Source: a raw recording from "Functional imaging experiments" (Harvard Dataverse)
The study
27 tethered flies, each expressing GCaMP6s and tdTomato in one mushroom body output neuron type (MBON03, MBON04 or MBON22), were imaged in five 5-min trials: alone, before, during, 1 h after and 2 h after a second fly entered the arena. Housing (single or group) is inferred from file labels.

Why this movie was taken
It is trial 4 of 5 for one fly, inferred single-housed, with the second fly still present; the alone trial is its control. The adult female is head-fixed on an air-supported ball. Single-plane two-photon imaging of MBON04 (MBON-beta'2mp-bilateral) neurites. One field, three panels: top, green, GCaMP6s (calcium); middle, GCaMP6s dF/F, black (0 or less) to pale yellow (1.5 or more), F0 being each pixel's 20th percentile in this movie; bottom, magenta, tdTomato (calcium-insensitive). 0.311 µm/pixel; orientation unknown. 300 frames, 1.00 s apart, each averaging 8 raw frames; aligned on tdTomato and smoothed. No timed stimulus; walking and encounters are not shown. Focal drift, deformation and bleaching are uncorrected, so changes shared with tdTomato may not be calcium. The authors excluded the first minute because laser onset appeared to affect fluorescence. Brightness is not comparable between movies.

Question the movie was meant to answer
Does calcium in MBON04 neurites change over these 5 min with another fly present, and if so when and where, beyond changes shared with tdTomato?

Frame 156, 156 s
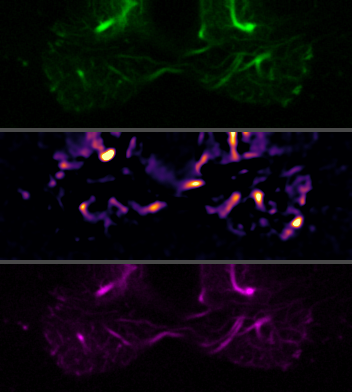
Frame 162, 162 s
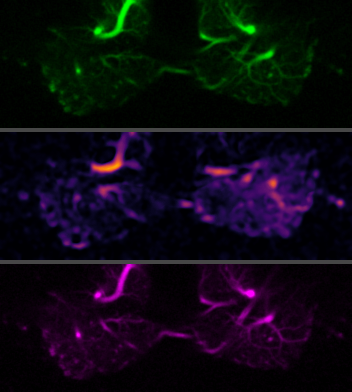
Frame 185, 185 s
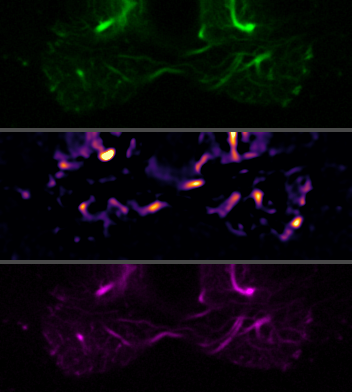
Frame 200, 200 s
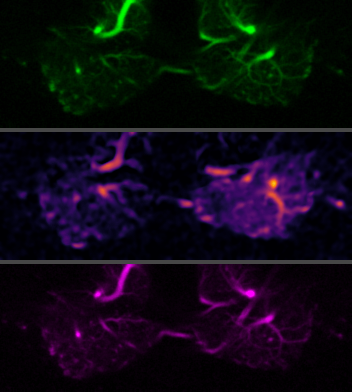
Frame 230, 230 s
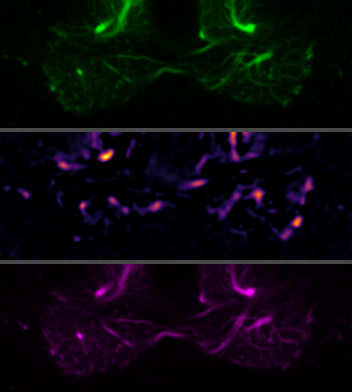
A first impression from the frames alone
The left-right balance of calcium differs between episodes at nearly the same brain position. Seen: at 200 s the right arbor fills strongly while the left is weak. At 171 s the two are much closer, and at 301 s they are about equal. tdTomato shows nearly the same neurites at these times. At 166 s the left falls back while the right stays high, and at 244-248 s the rise is almost confined to the right. Established: this type has one cell per hemisphere and sends axons to both sides. Inference: a fixed difference in sampling depth or indicator level would give a roughly constant ratio. A varying ratio suggests that the two MBON04 cells are recruited in different proportions, or that local input gates calcium in one axonal arbor. Small focus differences remain the main alternative.

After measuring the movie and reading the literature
Paired fly-brain axon fields vary in left-right calcium
In one fly, the left and right axon fields of a memory-circuit output neuron brighten together, but in two of its five recordings their relative calcium differs between episodes more than quiet-time scatter does, even when a calcium-insensitive marker looks nearly the same.

MBON04 has one cell per hemisphere and dense axons on both sides (PMC4273437). Does the calcium balance of the two axon fields change between spontaneous episodes?

The decisive tests, imaging both arbors in depth or labelling one cell, cannot be made here, and the best available test is negative in three of five movies of this single fly.

Most activity is shared. The arbors correlate at 0.87-0.94, with left changes about 0.6 of right changes. This fixed gain explains much of the visible 'right stronger' appearance.

In this movie something more remains. I compared frames over 15 s apart with matching tdTomato and equal right-arbor signal, after removing drift. The left differed by more than 6% in 38% of 117 active pairs but 4% of 727 quiet pairs. Restricting to steady frames gave 48% of 90 versus 3% of 348. For example, from frame 170 to 203 tdTomato changes by under 1%, right GCaMP by 0.0% and left by -9.4%. The left drop between these times spans the arbor and spares left dendrites. The 'before' movie agrees (37% of 106 versus 7% of 490). 'Alone', 'during' and 2 h do not: 14% versus 20%, 22% versus 18%, 5% versus 9%. These pairs share frames and few episodes, so the counts are not independent.

A second test, comparing episode residuals with quiet blocks, is nominally positive in four of five movies and clearly negative at 2 h. With more cautious errors this movie gives p=0.06.

One of my tests failed its control. Shared residuals between halves of an arbor looked like evidence for a hemisphere-wide calcium signal in all five movies, but tdTomato alone shows them in four. I withdraw that argument. Side-specific focus is real in these data, although tdTomato structure does not predict the calcium residual.

Two of the first reader's examples, 164-166 s and 244-248 s, include brain displacement; in the second the left also rises. Frame averaging can blend brief movement, and single-plane sampling could still produce the effect.

So a modest, activity-linked difference between arbors is seen in two movies, and a real calcium difference is slightly favoured. Its cause is untested. Local axonal input is possible, since MBON01, 29 and 30 contact this axon (PMC7909955); so are unequal recruitment or another labelled cell. It is not a social effect, being present before the second fly entered.

I found no source paper and no report of such shifts in adult MBON04. The nearest opened work concerns larval neurons under one-sided odour (PMC13537232).

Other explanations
1. Small out-of-plane or side-specific deformation, about 25%. For: the left cycles between focus positions; tdTomato itself has side-specific changes; active frames coincide with more movement, and focus error may scale with activity by sampling different branches. Against: matched and steady pairs, failed prediction.

2. One signal with fixed gain, saturation or different decay, about 12%. For: slope near 0.6 in all five movies accounts for most visible asymmetry; the 2 h movie fits it fully. Filtering helps slightly in 'before' and 'during'. Against: different left values at equal right signal.

3. Bleaching or slow drift, about 10%. For: quiet pairs far apart scatter in every movie. Against: effect remains after drift removal and divergence occurs within 4 s.

4. Side-specific optical shading, about 3%. Against: tdTomato and left dendrites unchanged in the f170/f203 comparison.

Unseparated within the favoured explanation: unequal recruitment of the two MBON04 cells (needs each axon to weight the two sides unequally), local axonal gating, or another labelled MBON. MB011B labels MBON01, 03 and 04 (PMC4273437); the driver used is not stated in the record.

Processing: each frame averages 8 raw frames, so brief movement or a sub-second lag is blended; rigid alignment leaves deformation; smoothing mixes neighbouring pixels but not the separate hemispheres. F0 division exaggerates the displayed asymmetry, but my ratios use the green and magenta panels. Single-plane sampling could still have produced the effect.

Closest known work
Nearest opened: PMC13537232 (passages), larval MBON presynaptic calcium compared between hemispheres; some MBON types keep laterality. Different: larva, one-sided odour, other cells. What would be new is a changing spontaneous balance between the two axon fields of adult MBON04.

PMC7909955 (opened, passages): axo-axonal inputs to MBON04 from MBON01, 29, 30, those from MBON01 biased to lateral and anterior axon; anatomy only.

PMC4273437 (opened, passages): MBON04 has one cell per hemisphere, sparse dendrites, dense bilateral axons; anatomy only.

PMC4416108 (opened, passages): M4/6 odour imaging, hemispheres treated as independent samples; not MBON04, and no left-right analysis in passages read.

PMC11778931 (opened, passages): driver lines; nothing of this kind in passages read.

PMC8956283, PMC10616905 (not opened): compartment or bouton differences in Kenyon cell axons.

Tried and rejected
- My own earlier '5 of 5 movies' reading from within- versus cross-arbor correlation and split-half residuals: withdrawn, because tdTomato alone shows the same pattern in four movies.
- Slower left kinetics: little or no gain.
- Whole-image tdTomato components: residual sd 0.033 to 0.029 here; hemisphere components fail out of sample.
- Dendrites and primary neurites as predictors of the residual: |r|<=0.10; commissure 0.36.
- Strictly one-sided episode at 244-248 s: not established.
- Social-phase specificity: rejected.
- Duplicate frames none; green saturation 0.1-0.2% of pixels.
- Before drift removal, active versus quiet scatter of log left was 0.050/0.046, 0.080/0.034, 0.058/0.053, 0.064/0.033, 0.041/0.045 in alone, before, during, 1 h, 2 h.
- A check stopped before printing; rerun as a check.

